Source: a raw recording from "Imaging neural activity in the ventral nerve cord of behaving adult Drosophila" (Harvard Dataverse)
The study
The authors open the dorsal thorax of adult flies for two-photon imaging of nerve cord and neck connective neurons during behaviour on an air-supported ball.

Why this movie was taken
It is one whole trial of many in flies expressing GCaMP6s and tdTomato in Moonwalker Descending Neurons (MDNs), a pair of brain-to-nerve-cord cells whose artificial activation in earlier work made flies walk backwards; their natural activity was unknown. Left: x-z cross-section of the neck connective; GCaMP6s cyan (calcium), tdTomato red (activity-independent), both white. Spots are not individually identified and may include other axons; the fly's left/right is unrecorded. 0.145 µm/px horizontally; vertical is depth, scale unknown, and optics elongate spots. Each frame averages 2 scans, smoothed, with fixed contrast and no added motion correction; shifts or changes shared by both colours suggest tissue motion. Right: simultaneous infrared side view, one snapshot per frame, so steps and walking direction are not resolved; yellow is a computed tint for moving pixels; black means no video (covered 0.8-245.4 s). 300 frames, 0.821 s apart. No air puff was recorded.

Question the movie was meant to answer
Does calcium in these axons change during the trial, and how does any change relate to the fly's movements?

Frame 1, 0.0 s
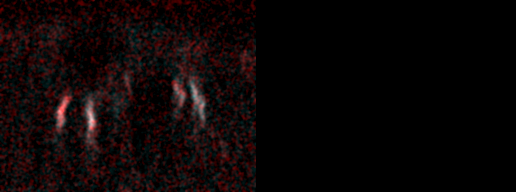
Moonwalker Descending Neurons carry commands from the brain through the neck connective to the leg circuits of the ventral nerve cord. In earlier work, forcing them to fire made flies walk backward, and other studies describe four such cells in all (PMC13001486). When an axon spikes, voltage-gated channels admit calcium, which GCaMP6s reports as a brightening that outlasts the spikes by about a second or more. TdTomato in the same axons does not follow calcium, so a real event should raise GCaMP6s alone, while tissue movement should alter both. The experiment asks whether these neurons become active when a fly chooses its own movements.

The connective, cut in cross-section, shows four clear labelled profiles, two on each side of the midline, plus a fainter one between them. Four would suit two axons per side, but each frame averages two scans, so a connective that jumped between them would also show one profile per side twice. Identity is unproven either way. All carry tdTomato, and GCaMP6s is modest: the outermost profile on one side is dominated by tdTomato, while its neighbour and the outer profile opposite show more balanced signal. Such differences may reflect displacement, expression or resting calcium as much as activity, so one frame gives only a starting level. The axons may be near rest, but behaviour is not yet recorded.

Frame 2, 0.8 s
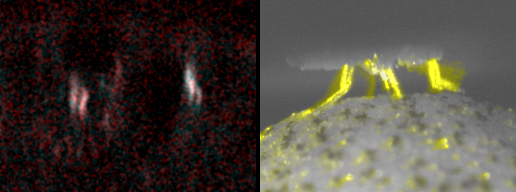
The fly is moving its legs but hardly turning the ball: the motion tint covers the front, middle and hind legs in view, while the ball carries only scattered specks of it. This is the first behavioural view, so neither the start of the bout nor its direction can be told.

The connective has moved with respect to the scan plane. The two profiles of each couple now lie much closer together, nearly merging on one side, and the faint central profile has shifted too. TdTomato moves along with GCaMP6s, so this is displacement, probably from forces that leg and body movements transmit to the neck. The spacing shrinks on both sides at once, which suggests that each couple may be one profile recorded at two positions, with a smaller jump between the two averaged scans this time.

The compact profiles look bright in both reporters, as overlap or better focus would produce. GCaMP6s has gained slightly on tdTomato on both sides since the first frame. Calcium could have risen, but one displaced frame cannot show that MDNs fired.

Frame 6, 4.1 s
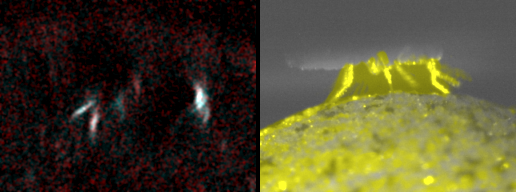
The fly moves from leg movement with little ball rotation to vigorous movement that drives the ball. Tint stays patchy on the ball through 1.6 s, then spreads across it from 2.5 s and remains at 4.1 s. Walking is likely, but its direction is unresolved.

The connective is being pushed and bent throughout: the profiles of each couple merge, separate and tilt differently from frame to frame, with both reporters moving together.

Calcium is probably rising on both sides as the bout develops. GCaMP6s gains on tdTomato from 2.5 s, and by 4.1 s the ratio between them has about doubled on one side since the first frame and grown by half on the other. Better focus or overlap would brighten both reporters, so it explains the compact bright profile on one side but not the changed ratio. The gain comes over several frames and after the ball began to turn, so it could be spiking recruited during the bout; it must persist or decay to count as MDN activity.

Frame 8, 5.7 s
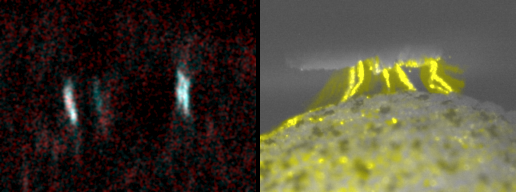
Both putative MDN profiles hold a raised calcium signal through 4.9 and 5.7 s, so it passes the persistence test I set at 4.1 s. The GCaMP6s excess is clearer on one side, where it is still growing; on the other GCaMP6s has slipped slightly, with tdTomato still prominent, yet it remains about twice its starting level. A shared rise, stronger on one side, is therefore the best reading. Unequal expression of the two reporters could make one side look more active than the other, but a fixed ratio could not produce the change since 0.0 s.

The faint central profile now looks like two weak neighbours, one GCaMP6s-rich and the other tdTomato-rich. Their contrast lasts through all three frames, which suggests that lasting expression differences can mimic activity in any single frame.

The fly is still stepping or shifting its legs, and the ball turns less by 5.7 s. If the excess is calcium, it should fade once spiking stops, allowing for GCaMP6s's slow decay. The connective is still being bent and displaced.

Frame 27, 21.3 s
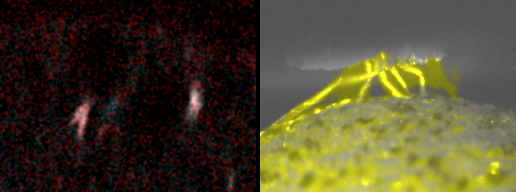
Both putative MDN profiles carry a prolonged, repeated calcium rise, then clear it. The GCaMP6s excess swells again near 9.0 s, dips by 10.7 s, and reaches its highest level so far at 13.1 s on both sides. It then falls steadily: the reporters are about level by 16.4 s and tdTomato dominates at 18.9 and 21.3 s. Displacement should affect both reporters, so this fits recurrent spiking on both sides, with calcium then cleared and GCaMP6s decaying.

The fly halts as calcium peaks. It drives the ball at 8.2 s, stops it briefly at 11.5 s, moves it strongly at 12.3 s, and stands nearly motionless from 14.0 to 16.4 s. Calcium was climbing before the standstill and falls throughout it, so MDNs may have fired around the last steps or the act of stopping, while standing itself does not sustain their activity. A steady connective makes the decline easy to trust. Vigorous movement returns by 17.2 s without a GCaMP6s excess, so general movement alone does not explain the signal. A link to backward walking remains possible, because direction is unresolved.

A GCaMP6s-rich central profile stays so throughout. At 18.9 s it appears twice, as the lateral ones do, which again points to displaced copies.

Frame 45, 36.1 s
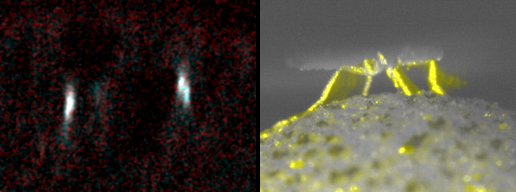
Both putative MDN profiles go through a second calcium rise and fall, and a third rise is starting. GCaMP6s gains on tdTomato by 23.8 s, exceeds it on both sides at 26.3 s, peaks near 27 s and remains high at 28.7 s. TdTomato dominates again at 31.2 and 33.7 s, then GCaMP6s rebounds at 36.1 s. The two sides change together, so they probably share excitatory drive from the brain. The profiles are still displaced, but the central GCaMP6s-rich profile stays so at 31.2 and 33.7 s while the lateral ones lose their excess, which argues against a general loss of GCaMP6s detection.

The fly keeps driving the ball through the second rise, with rotation strong at the 27-29 s peak, so a halt is not needed for calcium to climb. The third rise differs: it becomes clear at 36.1 s, when the ball turns very little and the legs shift only slightly. Strong rotation at 31.2 and 33.7 s comes with low calcium, so vigorous locomotion by itself does not predict the signal. MDNs may be recruited around some pauses or changes of direction, but single snapshots cannot show backward steps.

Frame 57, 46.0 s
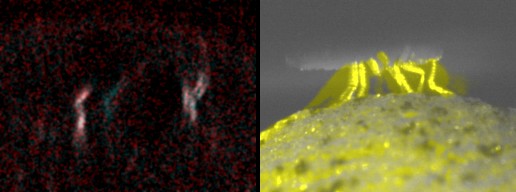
Both putative MDN profiles complete their third calcium rise, then return to a low level as the fly turns the ball faster. The GCaMP6s excess peaks at 36.9 s, as the ball starts to turn strongly again after the brief near-halt, and is still high at 37.8 s. Each side appears twice in these two frames, with the spacing changing together on both sides, as one profile caught at two positions would; both copies carry the excess, so it belongs to the axons rather than to overlap. The reporters are nearly balanced at 39.4 s, and tdTomato dominates both sides at 41.0 and 42.7 s, so spiking probably fell soon after 37 s while calcium was cleared and GCaMP6s decayed.

A smaller two-sided gain follows at 44.3 and 45.1 s and is gone by 46.0 s, as a brief, weak burst would produce; the legs are gathered under the body at 44.3 s.

The central profile remains GCaMP6s-rich at 46.0 s.

Ball markings blur at 41.0 and 42.7 s, so fast locomotion accompanies low calcium. MDNs are therefore probably not driving this bout, which may be forward walking, though its direction remains unresolved.

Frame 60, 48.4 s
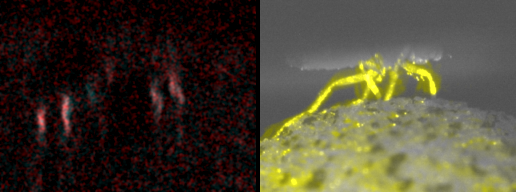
Both putative MDN profiles stay at low calcium as the fly continues moving. TdTomato dominates most of the signal from 46.0 to 48.4 s, with only a slightly more balanced mix on one side at first, so the small gain at 45.1 s faded without growing into another strong rise. The fly drives the ball strongly through 47.6 s, then turns it less at 48.4 s while its legs keep moving. Sustained locomotion without elevated calcium again suggests that MDNs are not driving this bout, whose direction remains unresolved. The slowing has not yet brought a calcium rise.

The connective is probably jumping sideways between the two averaged scans. At 47.6 s the GCaMP6s-rich central profile appears twice, with a spacing similar to that of the doubled profile on each side. The four lateral streaks are therefore best read as displaced copies of two lateral profiles, not as four separate axons.

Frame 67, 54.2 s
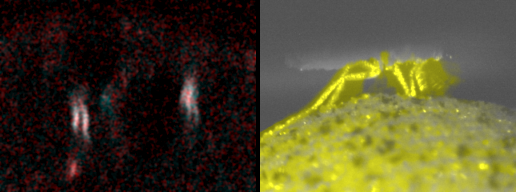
Both putative MDN profiles show a fourth strong calcium rise, and this one coincides with renewed strong ball rotation. TdTomato still dominates from 49.2 to 50.9 s, while the fly keeps stepping and the ball turns more slowly without stopping, so slowing alone is not enough to raise calcium. By 52.5 s GCaMP6s has climbed to about match tdTomato on both sides, roughly twice its level 1.6 s earlier, and it stays high at 53.3 s. The profiles were already compact at 50.9 s without this gain, so overlap alone does not explain it, and shared excitatory drive from the brain remains likely.

At 52.5 and 53.3 s the ball markings are smeared by fast rotation, as they were during the second rise. MDNs may therefore be active in only some bouts, possibly backward ones, but direction is unresolved. By 54.2 s GCaMP6s is slipping back, perhaps the start of decay. The tdTomato-rich spot below one side is unexplained; it could be a displaced axon segment.

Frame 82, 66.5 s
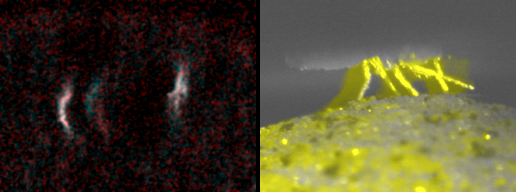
Both sets of putative MDN axons finish their fourth calcium rise and produce a fifth, among the strongest so far. TdTomato dominates by 55.8 s and still does at 58.3 s, when all profiles are dim. By 60.7 s GCaMP6s far exceeds tdTomato on both sides; it remains high at 62.4 s and is largely gone by 64.0 s. A rise within about 2.4 s and a fall over about 3 s fit a short episode of spiking followed by calcium clearance and GCaMP6s decay. The GCaMP6s-rich central profile stays faint at the peak, so the gain is specific to the lateral axons, which probably receive shared drive.

The fly moves its legs and the ball throughout, including during low calcium at 58.3 and 64.0 s, so movement alone again does not predict the signal. Backward stepping remains untested.

At 66.5 s the reporters are more balanced, too weakly to count as another rise. The profiles' V, loop and curved shapes probably reflect the connective moving during scanning.

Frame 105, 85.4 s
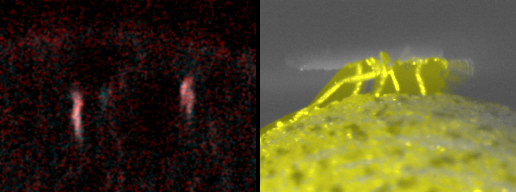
Both putative MDN profiles rest at low calcium, then produce a sixth rise and decay around a very brief halt. The balanced signal at 66.5 s did not develop: tdTomato dominates on both sides from 69.8 to 75.5 s. By 78.8 s GCaMP6s clearly exceeds tdTomato on both sides, while the central profile stays faint. The excess holds to about 80 s, the reporters are mixed at 82.1 s and tdTomato dominates again at 85.4 s, as expected if a shared burst of spiking ended and calcium was then cleared.

The fly's legs are gathered under the body at the 78.8 s peak while the ball is still moving. At 79.6 s the ball has almost stopped, the other visible legs are planted, and what is probably a front leg sweeps forward off it; by 80.4 s the ball is turning again. Calcium thus rose before a near-halt, as it did before 14.0 s. In many low-calcium frames one leg, probably a hind leg, instead reaches far out along the ball, as at 75.5 and 85.4 s. Drawing the hind legs in would suit an MDN command, since hind leg flexion begins backward walking in other work (PMC13001486). However, legs were also gathered at 66.5 s with only balanced signal, and single snapshots could simply catch different step phases.

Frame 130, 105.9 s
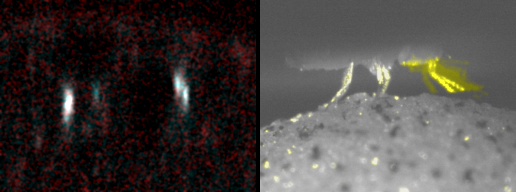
Both putative MDN profiles produce a seventh calcium rise during walking, then an eighth that starts before the fly stops. TdTomato dominates most strongly at 88.6 s, when the ball is blurred by fast rotation. GCaMP6s then gains on both sides and peaks near 93.6 s, and an uneven, partly raised signal lasts to about 99 s while the fly keeps driving the ball, as repeated spiking would produce. TdTomato leads again by 101.0 s. The hind leg reaches far back at 95.2 s, in a dip of the signal.

By 103.4 s calcium is rising again, and it peaks on both sides at 104.2 s with the ball still turning strongly. The excess survives a large sideways displacement in that frame, so focus does not explain it. At 105.1 s the ball has slowed sharply, and at 105.9 s it is still: the other visible legs are planted, and what are probably the front legs move together off the ball, as in grooming. GCaMP6s has already begun to fall by then. MDNs therefore fired before or during the stop, not because the fly was standing, which repeats the order seen before 14.0 s. They may brake forward walking or drive a few unresolved backward steps.

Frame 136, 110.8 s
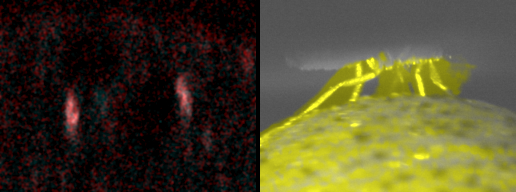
Both putative MDN profiles clear the eighth calcium rise while the fly stands still. GCaMP6s still shows an excess at 106.7 s, the reporters are roughly balanced at 107.5 s, and tdTomato dominates both sides by 108.3 s. The ball barely moves during this fall, and the central profile stays GCaMP6s-rich, so neither violent displacement nor a general loss of GCaMP6s detection is a good explanation. Half of the gain is lost about 3 s after the 104.2 s peak, which fits spiking that had stopped or sharply declined, with calcium cleared and GCaMP6s decaying.

What are probably the front legs keep moving off the ball through 108.3 s as calcium falls, so this grooming-like action probably does not drive MDNs. By 109.2 s they are lowered to the ball. At 110.0 and 110.8 s the fly moves all visible legs and turns the ball rapidly, yet tdTomato still dominates: starting to walk does not itself require MDN activity. The rise belongs to the stop or the steps just before it, whose direction is unresolved.

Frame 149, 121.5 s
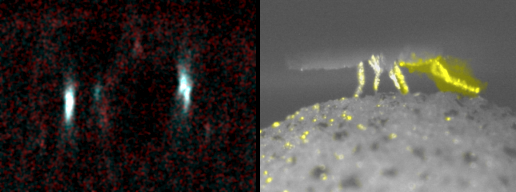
Both putative MDN profiles produce a weaker rise during walking, then a strong one as the fly comes to a stop. GCaMP6s gains on tdTomato by 112.4 s and about matches or slightly exceeds it from 113.3 to 114.1 s while the ball turns fast; tdTomato regains dominance on one side by 116.5 s and on both by 118.2 s. This is a ninth calcium rise, with no stop near it.

By 119.8 s GCaMP6s clearly exceeds tdTomato on both sides, so the tenth rise began within about 1.6 s and probably reflects shared drive. The fly is still moving its legs and the ball then, although the ball appears to be slowing, and the signal peaks at 120.6 s with the ball nearly stopped and the legs gathered. By 121.5 s the ball is still and most legs are planted, while what is probably a front leg sweeps forward off it, with GCaMP6s still high.

Calcium thus rose before the standstill, as at 14.0 and 105.9 s, which strengthens the view that the last steps or the act of stopping matter more than grooming-like movement. MDNs may help brake walking or drive a few backward steps, but direction remains unresolved.

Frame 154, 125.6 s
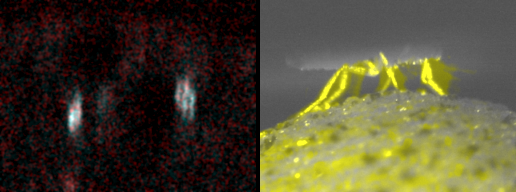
Both putative MDN profiles lose part of the tenth calcium rise while the fly stands still, but do not clear it. GCaMP6s still exceeds tdTomato at 122.3 s and loses ground at 123.1 s. TdTomato gains first on one side at 123.9 s, and the reporters are nearly level on both sides at 124.8 s. That is still about twice the low level seen before the rise, whereas at the 106-109 s standstill the signal fell to a low level. Spiking therefore probably tapered or recurred here rather than stopping at once. The ball is still for the first part of this fall and the central profile remains GCaMP6s-rich, so displacement is a poor explanation.

What are probably the front legs keep moving off the ball at 122.3 and 123.1 s as the signal falls, so grooming-like movement does not drive MDNs. By 123.9 s they are lowered, and at 124.8 s the fly is moving all visible legs and driving the ball with calcium still raised. Three standstills, each with calcium rising before it and falling during it, make a link to stopping, or to the steps just before it, more credible.

At 125.6 s GCaMP6s regains some ground on one side, but the connective is being displaced, so one frame cannot establish another rise.

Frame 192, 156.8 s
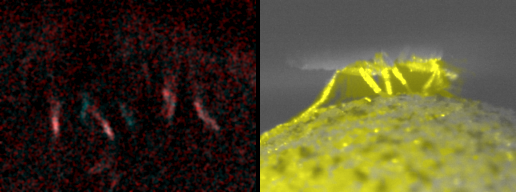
Both putative MDN profiles return to low calcium, then go through an eleventh rise and fall while the fly walks. The excess left at 125.6 s fades within about 2 s, and tdTomato dominates at 130.5 and 136.2 s. GCaMP6s then climbs on both sides within about 2 s, peaks at 137.9 s and stays in excess through 139.5 s, so spiking probably continued or recurred. It has largely fallen by 144.4 s. A smaller, uneven second gain runs from about 145 to 150 s, and tdTomato dominates again at 151.8 and 156.8 s.

The fly moves its legs and the ball throughout the main rise, with low as well as high calcium. No standstill comes near it, so stopping is not required, though backward steps could have been missed. The ball does slow sharply at 148.6 s, during the smaller gain.

At 156.8 s the central and both lateral profiles appear twice with similar spacing. One jump of the connective explains all three doublings, which is strong support for two lateral profiles, each of which could still hold more than one axon.

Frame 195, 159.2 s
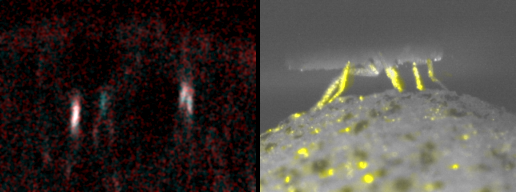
Both putative MDN profiles start to gain calcium as the fly almost halts, probably the onset of a twelfth rise. TdTomato dominates both sides at 157.6 and 158.4 s, while the fly moves all its visible legs and drives the ball fast. By 159.2 s the ball is almost still and the legs shift only slightly; GCaMP6s has nearly doubled relative to tdTomato on both sides, approaching it overall and matching or exceeding it in part of one profile. A steadier connective should brighten both reporters, but the profiles were already compact at 157.6 s without this GCaMP6s gain, so shared new spiking is the better explanation.

This halt differs from the three standstills, where calcium was already high before the ball stopped. Here the gain appears within the same 0.8 s step, so whether spiking preceded the halt, accompanied it or drove a brief backward step cannot be told. It must persist or grow to be secure.

Each side is a single streak at 157.6 s, which again favours two lateral profiles over four axons.

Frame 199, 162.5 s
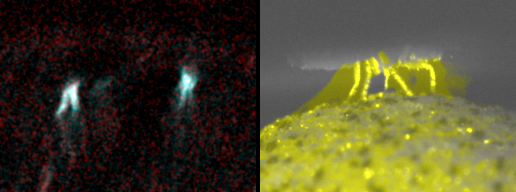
Both putative MDN profiles carry the twelfth calcium rise through, and they do so as the fly starts moving again. GCaMP6s overtakes tdTomato on both sides by 160.0 s, strengthens to a peak at 161.7 s and is still in clear excess at 162.5 s. The ratio climbs for about 3 s after the near-halt, so spiking probably continued or recurred through the restart, under shared drive. The central profile stays faint. The excess survives the sideways displacement at 161.7 s, so motion does not explain it.

The ball is already turning strongly at 160.0 and 160.9 s, and the legs keep moving through 162.5 s. The near-halt at 159.2 s was therefore only momentary, and most of this calcium belongs to the movement after it, unlike the longer standstills, where calcium fell. Fast walking with low calcium, a pause, then movement with high calcium is what a switch to backward walking could look like, but direction remains unresolved.

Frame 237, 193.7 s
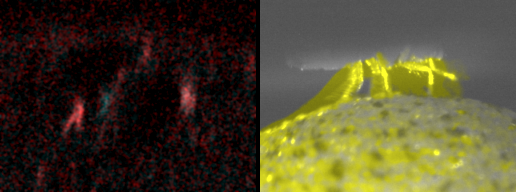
Both putative MDN profiles finish the twelfth calcium rise, produce a thirteenth, then settle at low calcium for about 15 s. TdTomato is slightly dominant at 167.4 s. GCaMP6s gains from 169 s, peaks on both sides at 172.4 s among the strongest signals of the trial so far, and stays in excess to about 175 s. By 178.1 s most of that gain is gone, though one side stays more balanced. The plateau of about 3 s suggests that spiking continued or recurred rather than ending at the peak. TdTomato dominates from 178.9 to 193.7 s.

The profiles are compact in several low-calcium frames without this gain, as at 188.8 s, and the central profile changes little, so shared excitatory drive remains the best explanation.

The fly moves its legs and the ball through the rise, then nearly stops at 175.6 s: the ball is almost still, most legs are planted, and what is probably a front leg sweeps forward off it, with calcium already falling. High calcium thus again precedes a halt, though a brief one. During the long low-calcium stretch the fly drives the ball without a single pause, so locomotion can run on with MDNs quiet.

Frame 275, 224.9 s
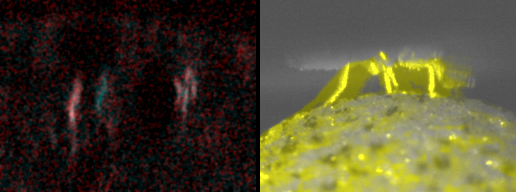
Both putative MDN profiles stay at low calcium through 218 s, with only faint ripples, then produce a strong fourteenth rise and largely clear it. GCaMP6s begins to surge on both sides by 219.1 s, peaks at 220.8 s, about four times its level 3 s before relative to tdTomato, and has lost half of the gain within about 2.5 s. By 224.9 s tdTomato is dominant on one side and slightly so on the other, as residual calcium would leave. The profiles were already compact at 217.5 s without this gain, and the central profile stays faint at the peak, so a shared burst of spiking is the best explanation.

The fly drives the ball without stopping through the quiet stretch, which with the preceding interval makes about 40 s of locomotion without a clear MDN event. It also keeps moving through the rise; the ball only slows at 222.4 s as calcium falls. The legs are more gathered at 220.0 s, as at 78.8 s, but a single step phase could explain that, so backward walking remains untested.

At 204.4 s a mixed profile lies where displaced lateral and central copies would overlap, again favouring two lateral profiles.

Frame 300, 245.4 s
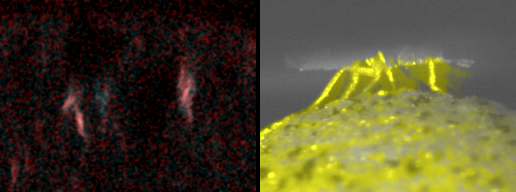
Both putative MDN profiles end the trial at low calcium while the fly keeps moving its legs and the ball, after one more weak event. The residual signal at 224.9 s fades and tdTomato dominates by 228.2 s. GCaMP6s then gains on both sides together at 230.6 s, nearly matching tdTomato, and declines over the next 4 s; tdTomato leads again by 234.7 s and at 238.8 and 245.4 s, with only a slightly more mixed signal on one side at 242.1 s. The shared timing and gradual fall fit a weak burst of spiking better than displacement, although the connective is jumping at 230.6 s.

The doubled profiles at 230.6 and 234.7 s, central one included at 230.6 s, again fit displaced copies. The tdTomato-rich spot low beside one profile comes and goes, so it may be another labelled process shifted into the scan plane.

Across the trial, calcium rose episodically and on both sides together, often before or at a halt, while walking often continued without it. MDNs are therefore probably recruited for particular actions, not locomotion in general. Stopping and backward walking are plausible ones, but resolving step direction or ball rotation would be needed to test them.

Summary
Moonwalker Descending Neurons carry brain commands through the neck to leg circuits in the nerve cord. Spiking admits calcium, which raises GCaMP6s but not tdTomato.

The putative MDN axons began at a low level at 0.0 s, then produced about fourteen calcium rises, on both sides together. A prolonged first episode peaked at 13.1 s; later peaks came at 27.1, 36.9, 52.5, 60.7, 78.8, 93.6, 104.2, 113.3, 120.6, 137.9, 161.7, 172.4 and 220.8 s, with weaker gains near 45, 149 and 230.6 s. GCaMP6s rose two- to fourfold relative to tdTomato. Half of a gain was usually lost within 2.5-3.5 s of its peak, as calcium clearance and GCaMP6s decay would produce; slower falls after 120.6, 137.9 and 172.4 s suggest continued spiking.

The fly moved for most of the trial. It stood still at 14.0-16.4, 105.9-109.2 and 121.5-123.1 s, and halted briefly at 11.5, 159.2 and 175.6 s. Calcium stayed low from 179 to 218 s, while it drove the ball without a pause. Lateral and central profiles often double with matched spacing (156.8 s), so there are two lateral profiles displaced during scanning, not four resolved axons.

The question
Calcium very probably changes: GCaMP6s exceeds tdTomato at 36.1 s, whereas tdTomato dominates at 85.4 s in similarly compact profiles, so displacement alone is a poor explanation. The two sides' ratios follow each other closely (correlation 0.96).

The relation to movement is partly resolved. Walking does not require raised calcium (110.0-110.8 and 179-218 s). Calcium was higher when the ball was still than in the trial as a whole, and before all three standstills it was rising while the fly still moved, then fell as the fly stood. Yet several rises came with continuous ball rotation (27.1, 52.5, 60.7, 137.9 and 220.8 s), so stopping is not required either. MDNs seem to join particular actions. Backward walking could be one, but it remains untested because stepping direction is unresolved and the axons are not individually identified.

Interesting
1. The two lateral profiles rise and fall together within one 0.8 s frame. Shared brain input could do this, and so could coupling: gap junctions between the four adult MDNs are reported to synchronise their firing (PMC13001486). I am confident of the pairing, not of its cause. Recording both sides with that coupling removed would separate them.

2. Calcium rose 1-3 s before each standstill (14.0, 105.9 and 121.5 s) and fell while grooming-like front-leg movements continued at the last two. A route exists: adult MDNs contact Pair1 neurons, whose activation arrests forward walking but spares grooming (PMC8298091). Confidence is moderate. Another trial of this fly also had raised calcium when the ball was still, but a second fly did so at only some stops and a third, given air puffs, showed no overall link. Silencing Pair1 or MDNs during full-rate ball tracking would test it.

3. While calcium was rising and the ball turning, the rearmost leg reached less far back than otherwise, as at 59.9, 78.8 and 170.7 s, and this recurred in the other trial of this fly. Hind leg flexion starts MDN-driven backward walking (PMC13001486), so these could be attempted backward steps. Confidence is low without leg tracking, which would decide it.

4. A central GCaMP6s-rich profile changed little during lateral rises (60.7 and 220.0 s). It could be another labelled neuron with a different reporter ratio. Tracing it to its cell body could identify it.

